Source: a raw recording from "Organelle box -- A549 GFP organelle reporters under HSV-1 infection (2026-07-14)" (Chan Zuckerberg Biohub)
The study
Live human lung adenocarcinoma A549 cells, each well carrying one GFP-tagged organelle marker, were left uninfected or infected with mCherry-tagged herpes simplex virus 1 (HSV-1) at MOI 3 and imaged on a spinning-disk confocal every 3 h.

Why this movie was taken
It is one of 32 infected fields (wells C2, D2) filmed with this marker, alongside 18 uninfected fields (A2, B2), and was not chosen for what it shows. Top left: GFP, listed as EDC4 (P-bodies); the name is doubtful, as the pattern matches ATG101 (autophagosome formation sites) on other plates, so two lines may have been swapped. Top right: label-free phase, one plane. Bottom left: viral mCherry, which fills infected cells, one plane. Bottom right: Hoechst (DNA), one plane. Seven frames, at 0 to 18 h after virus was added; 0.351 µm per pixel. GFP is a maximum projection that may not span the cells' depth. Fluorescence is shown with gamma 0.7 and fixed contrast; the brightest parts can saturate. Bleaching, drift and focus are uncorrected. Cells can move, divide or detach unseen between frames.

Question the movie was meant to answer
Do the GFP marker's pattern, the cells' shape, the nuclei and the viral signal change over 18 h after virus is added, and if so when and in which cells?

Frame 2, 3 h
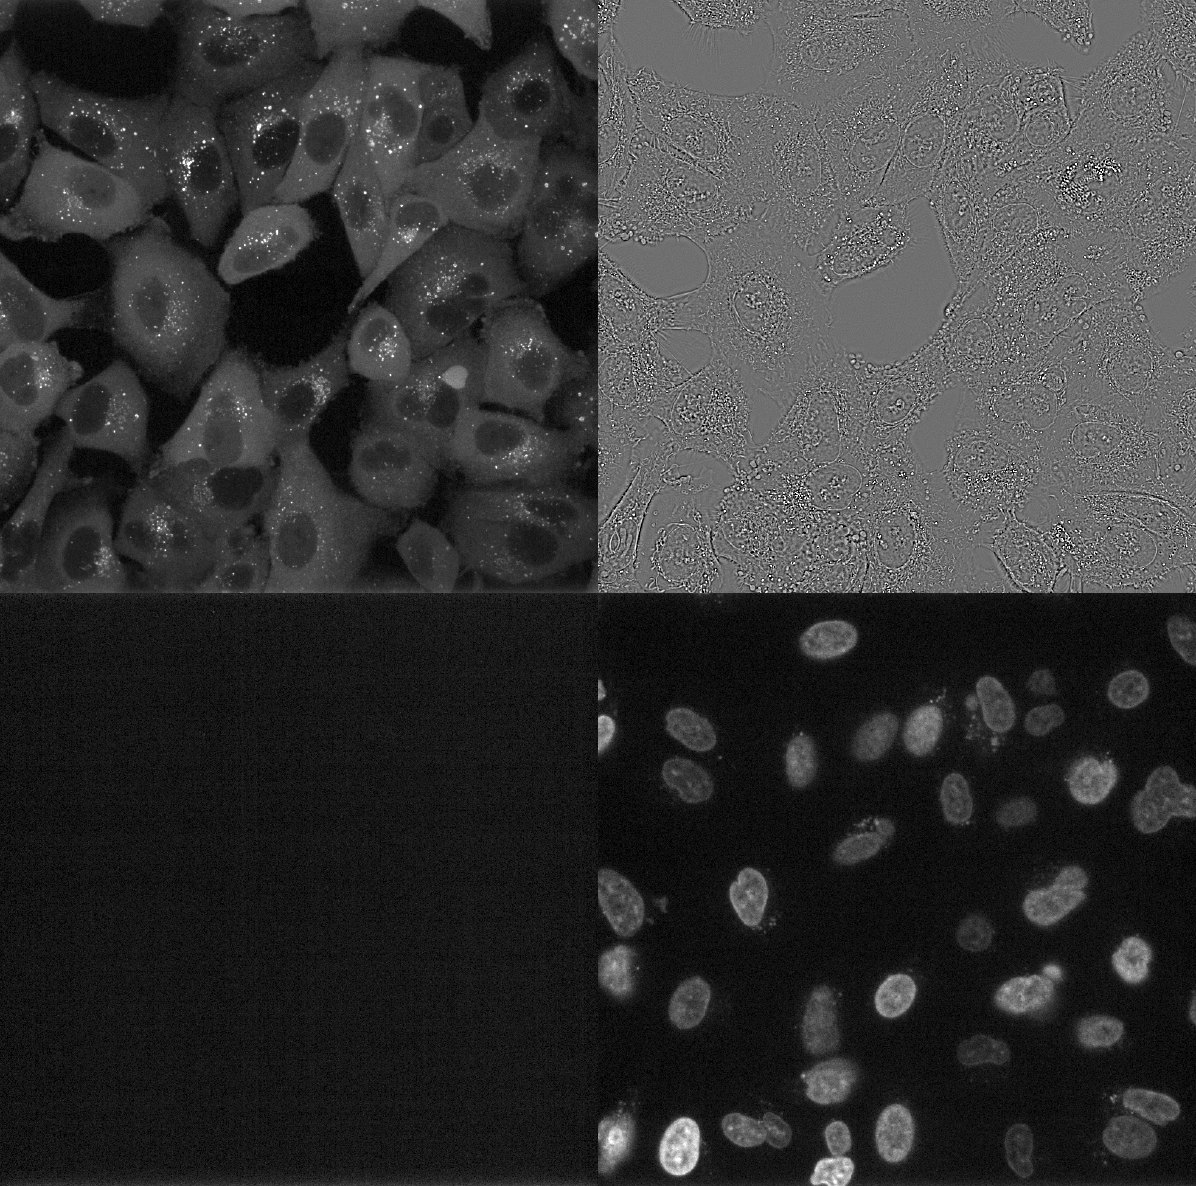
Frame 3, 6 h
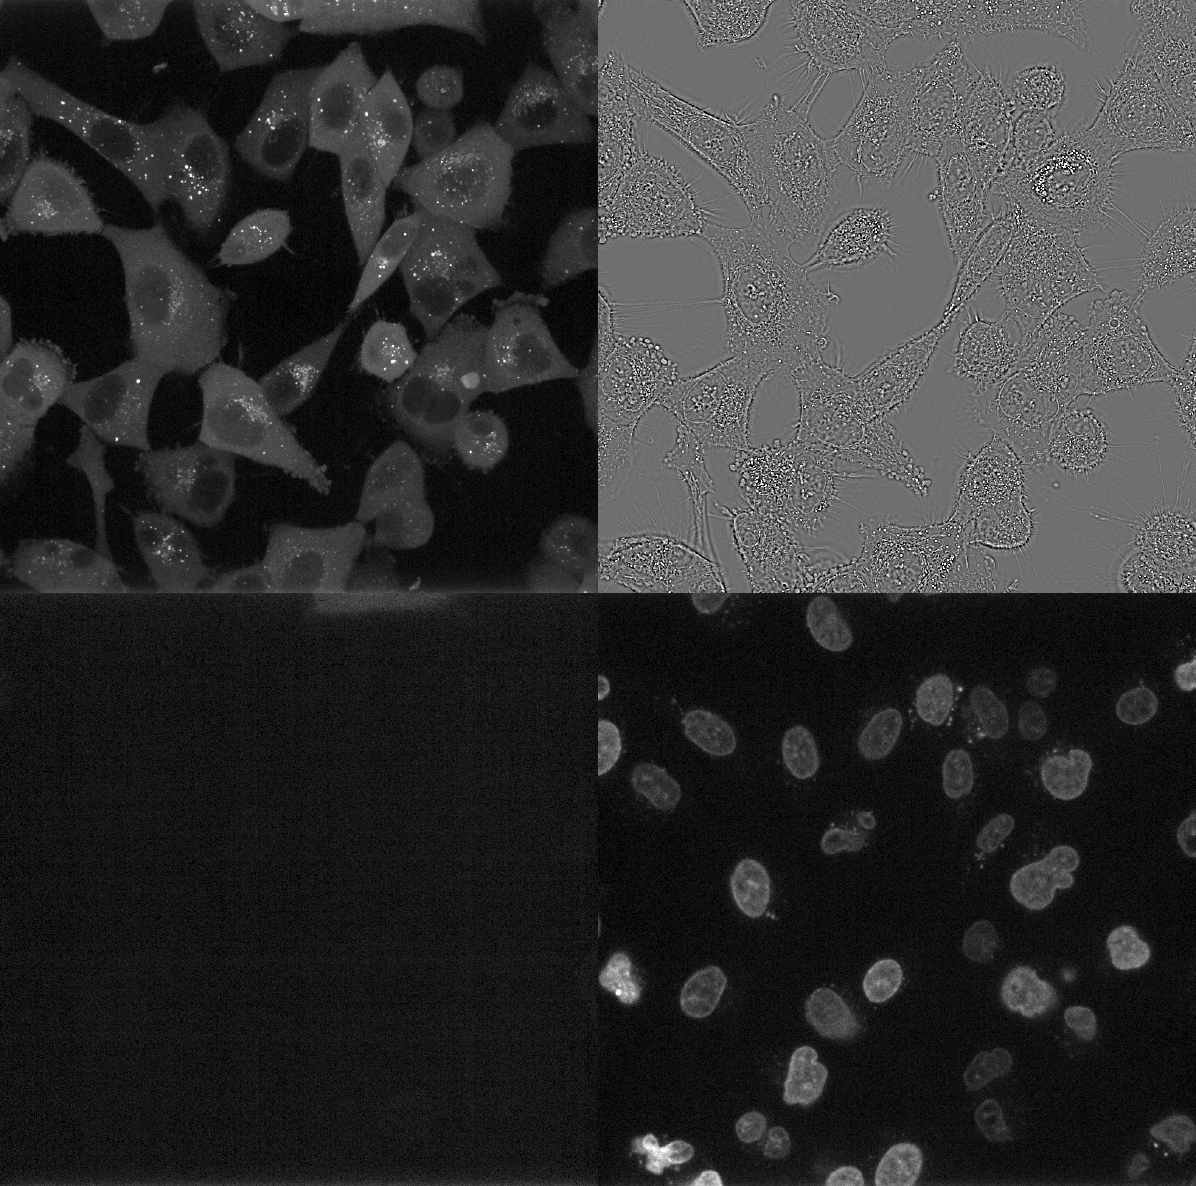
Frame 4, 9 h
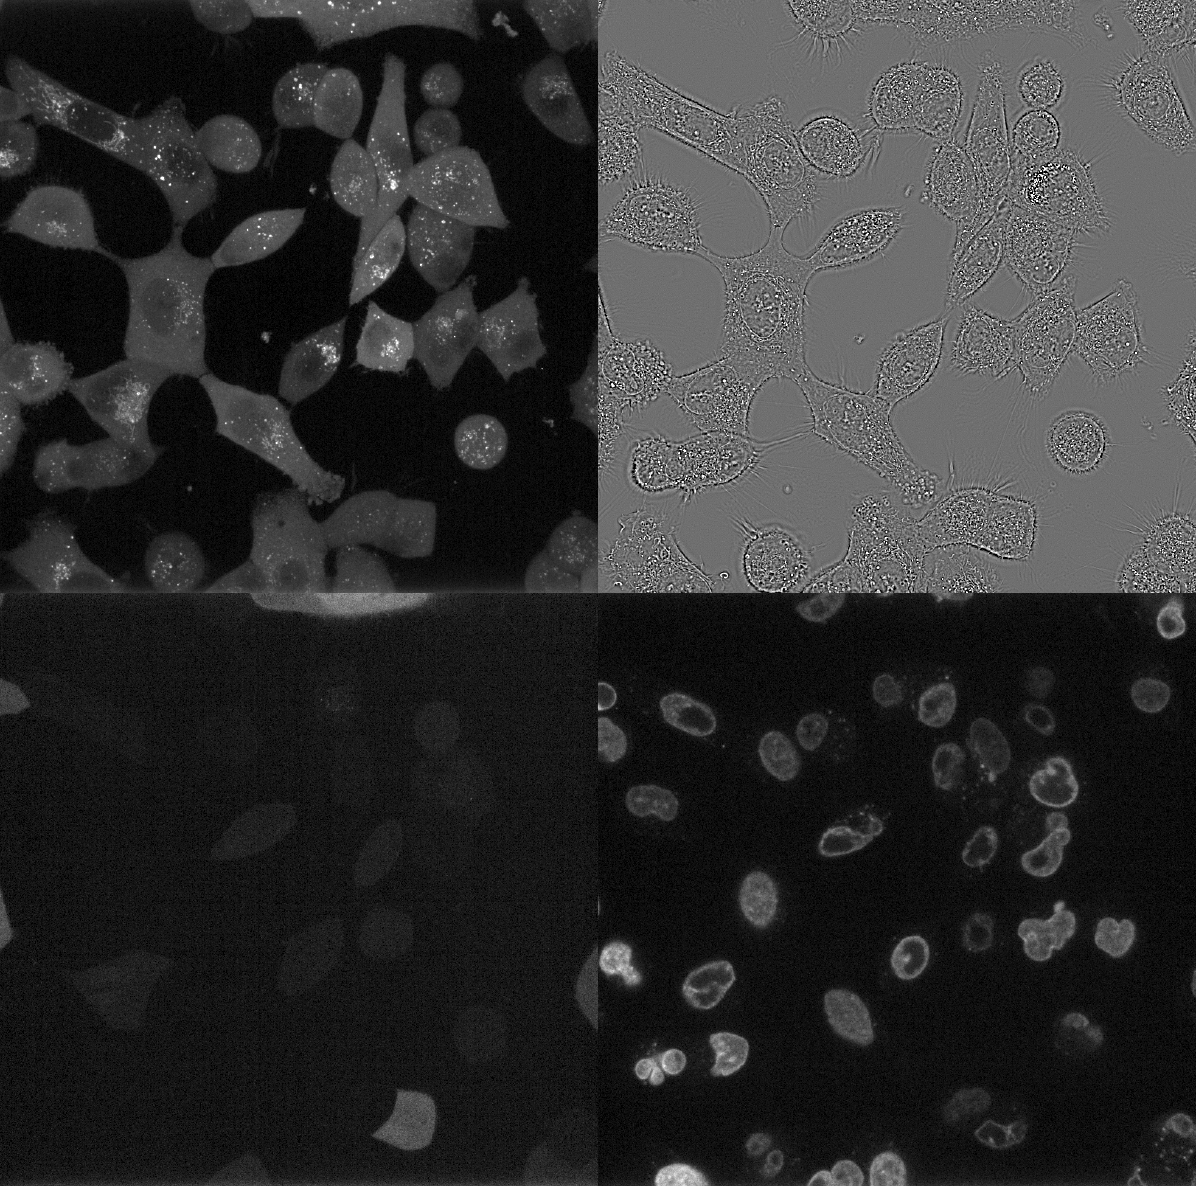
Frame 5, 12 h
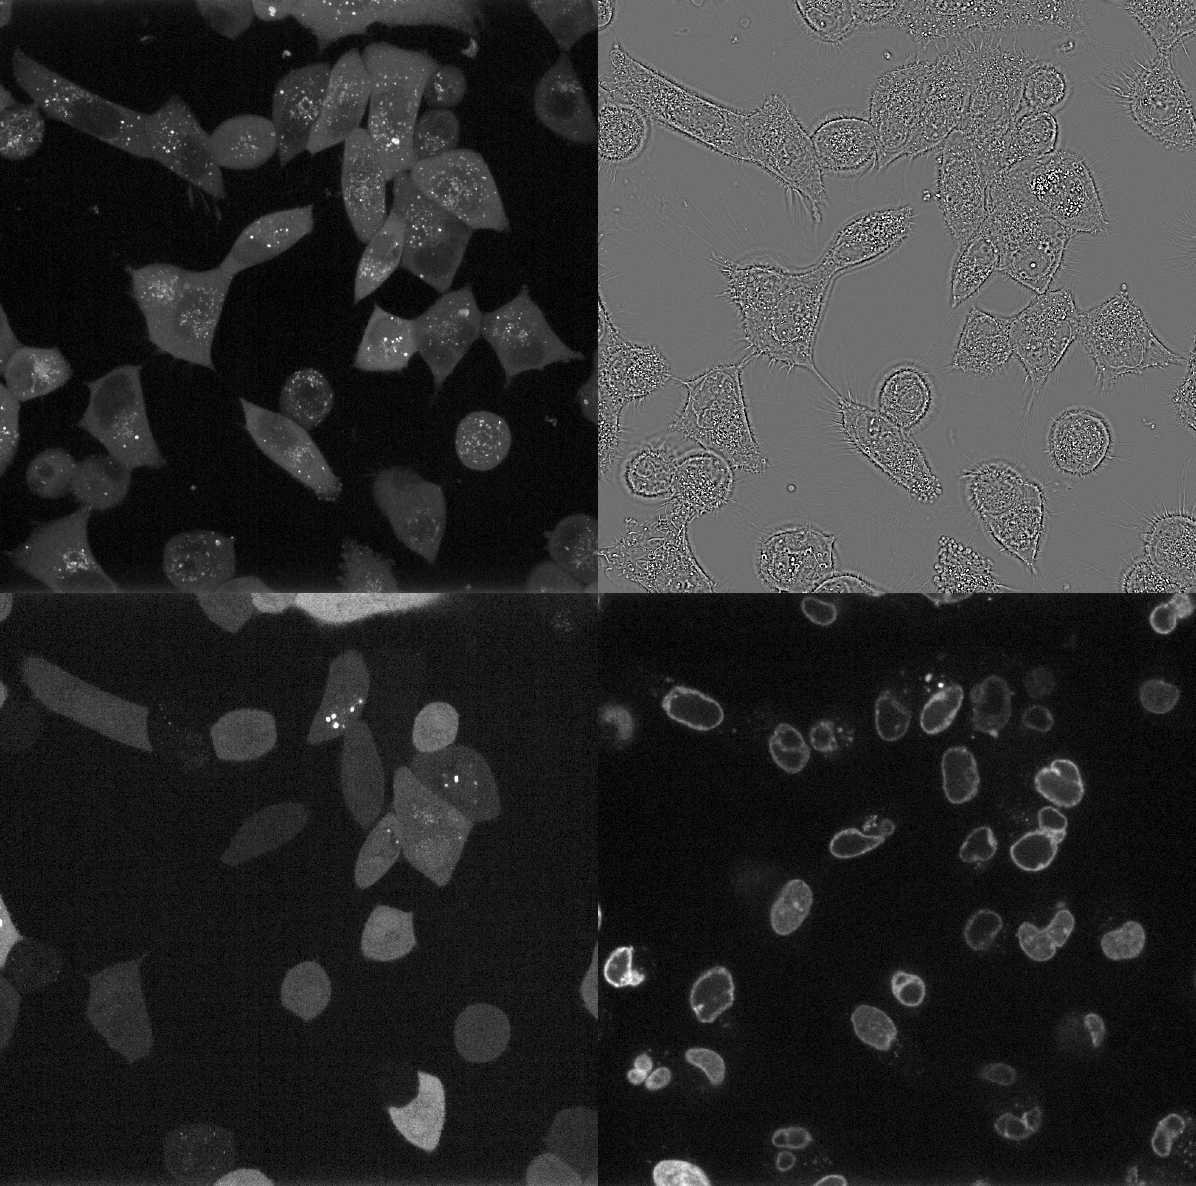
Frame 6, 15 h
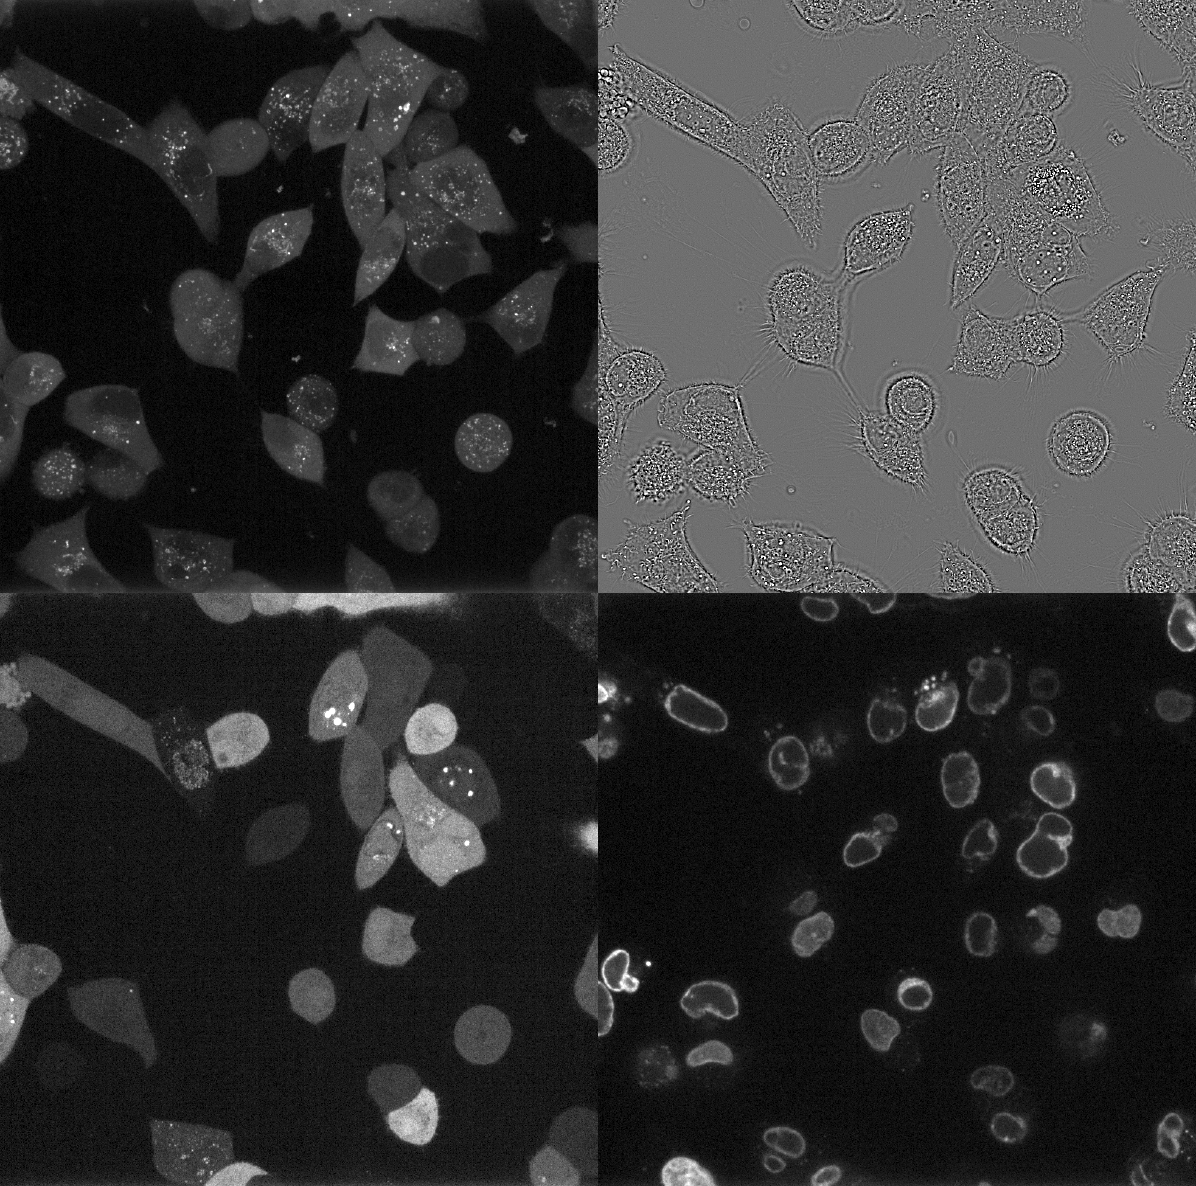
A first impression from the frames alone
Cells retract nearly in step, while viral reporter onset is spread over 12 h and sometimes never comes. Seen: most cells shrink and separate within one 3 h interval (3 to 6 h), when only the top-edge cell has clear mCherry. Reporter onset then runs from 6 to 18 h. The elongated cell contracts yet stays mCherry-negative with textured chromatin to 18 h, and the earliest positive cell stays broad in the part in view. Uninfected fields spread instead. Known: HSV-1 causes cell rounding, and tegument proteins act on entry. Inference: a trigger shared by all cells, such as incoming virion proteins, soluble factors in the inoculum, neighbour signals or loss of sheet tension, may drive retraction separately from productive gene expression. Infection ahead of a slow reporter is the simplest alternative.

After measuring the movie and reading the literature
Infected sheet shrinks before virus marker shows
In four herpes-infected fields the cell sheet starts to pull back before most of it shows the virus's red marker, and many cells that are still not red already have altered DNA, so the marker is probably just late; cell by cell, this order was established in only 20 of 53 cells that turned red.

Field by field, the first reader is right: 4 of 4 infected fields lose cell cover before most cells show mCherry. In the main field cover falls from 0.81 to 0.55 between 3 and 6 h, with mCherry over only 4% of cell area at 6 h against a 2% floor; two of two uninfected fields spread.

Cell by cell the claim is much weaker. My first retraction criterion also fired in 10 of 14 control cells and was dropped. A stricter one, which fires in 2 of 14 controls, puts retraction before reporter onset in 20 of the 53 interior cells that turn red. Nor is it in step: cells lose area fastest at different intervals, and only one of three other infected fields shares the 3-6 h step. The elongated cell contracts mostly at 9-15 h, later than its field. It stays mCherry-negative with textured chromatin to 18 h, as described. The broad top-edge cell is mostly outside the frame and cannot be judged.

Is mCherry a late witness? The Hoechst channel suggests so. Of 99 tracked cells still mCherry-negative at 6 h, chromatin moved towards the nuclear edge in 80, against 20 of 43 in controls; 46 exceeded the control range, against 1 of 43. The shift is present in cells that had not yet shrunk, so rounding alone does not produce it. One cell has a ring nucleus at 6 h and turns red at 9 h. Published work has late gC-mCherry appearing as cells begin to round, with stress-fibre change a stage earlier, and reporter onset spread over hours. I infer, at about 70%, that retraction is mostly early cytopathic effect ahead of a slow reporter.

Several results do not help that reading. Over half of the negative cells (53 of 99) lack a clear rim at 6 h. The size of the chromatin shift does not predict onset, and does not separate never-red from later-red cells. Onset does not predict relative area loss at 6 h, and later-onset cells are relatively smaller at 9-12 h. Three of 28 full tracks here retract with neither ring nor red.

The GFP projection and threshold are unlikely to have produced the field-level loss, but single-cell outlines in the confluent sheet are unreliable and Hoechst is one focus-sensitive plane. Cause is untested: no immediate-early stain or UV-inactivated virus exists here. The record has no paper. What remains is a quantified example of a known ordering, plus a small unexplained subset.

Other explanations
(a) Trigger separate from productive gene expression (virion proteins, inoculum, neighbour signals), the first reader's view: about 15% as main cause. For: onset and relative area loss are uncoupled at 6 h; cells 18, 22, 24. Against: chromatin already shifts in 80/99 reporter-negative cells, and the timing of the largest step differs between fields. Test needed: UV-inactivated virus, inoculum supernatant; not available.
(b) Loss of sheet support when neighbours leave: plausible contributor, e.g. cells 24 and 18 contracting after gaps open; unlikely alone, since uninfected cells beside gaps spread. Not measured.
(c) Abortive infection in the never-red cells: compatible; untestable without a viral stain.
(d) Artefact: GFP is a maximum projection that may miss depth, and a fixed threshold could lose thin or dim edges. Three thresholds agree; mean GFP in the mask barely changes across the main step (57.1 to 55.7); phase outlines look concordant by eye (not measured); controls do the opposite. Unlikely for the field-level loss; segmentation error is a real problem for single cells. The single-plane mCherry and Hoechst could miss tall cells or shift the rim ratio with focus.
(e) Handling or medium: controls expand, but no mock inoculum is described.

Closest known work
All opened as keyword passages, not read whole.
Nearest: PMC7948757: eYFP-ICP0/gC-mCherry HSV-1; rounding usually at stage 3, when late gC-mCherry appears, stress-fibre changes from stage 2; stages vary between cells. Same: cytoskeletal change ahead of a red reporter. Left as new: footprint against reporter in live A549, and a few never-red retracted cells.
PMC5671993: mCherry HSV-1 onset differs >3 h between cells; passages read measure no retraction.
PMC6570482: ICP4-YFP, MOI 2, about half of fibroblasts positive, others mostly abortive; no area tracking in passages read.
PMC6249643: HSV-1-GFP (CMV promoter), HeLa, MOI 10, CPE from 8-10 h.
PMC5215335: pUL7-pUL51 stabilises focal adhesions; mutants round faster, so this tegument pair opposes rounding.
PMC10374626: cells later in infection smaller and rounder; uninfected neighbours change too.
PMC2882321: ICP0 dismantles microtubules; candidate mechanism only.

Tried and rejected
Permissive '<65% of first areas' criterion: failed in controls (10/14 called); its order counts, and the area-versus-rim order built on it (area first in 7/14, 10/14, 12/16, 9/16), are not used. Absolute area at 6 h versus onset (rho=0.39, p=0.002) vanished after dividing by starting area. Rim threshold before mCherry: 7/14, 11/14, 2/16, 8/16, mixed and against in D2_8. Cell 18's 281 and 241 µm² were mis-splits. Interior never-red cells in D2 fields: D2_8 13 and D2_9 25 look blebbed or dying, D2_8 8 has a ring; D2_8 27, D2_9 24 and 30 remain possible, 30 near threshold.

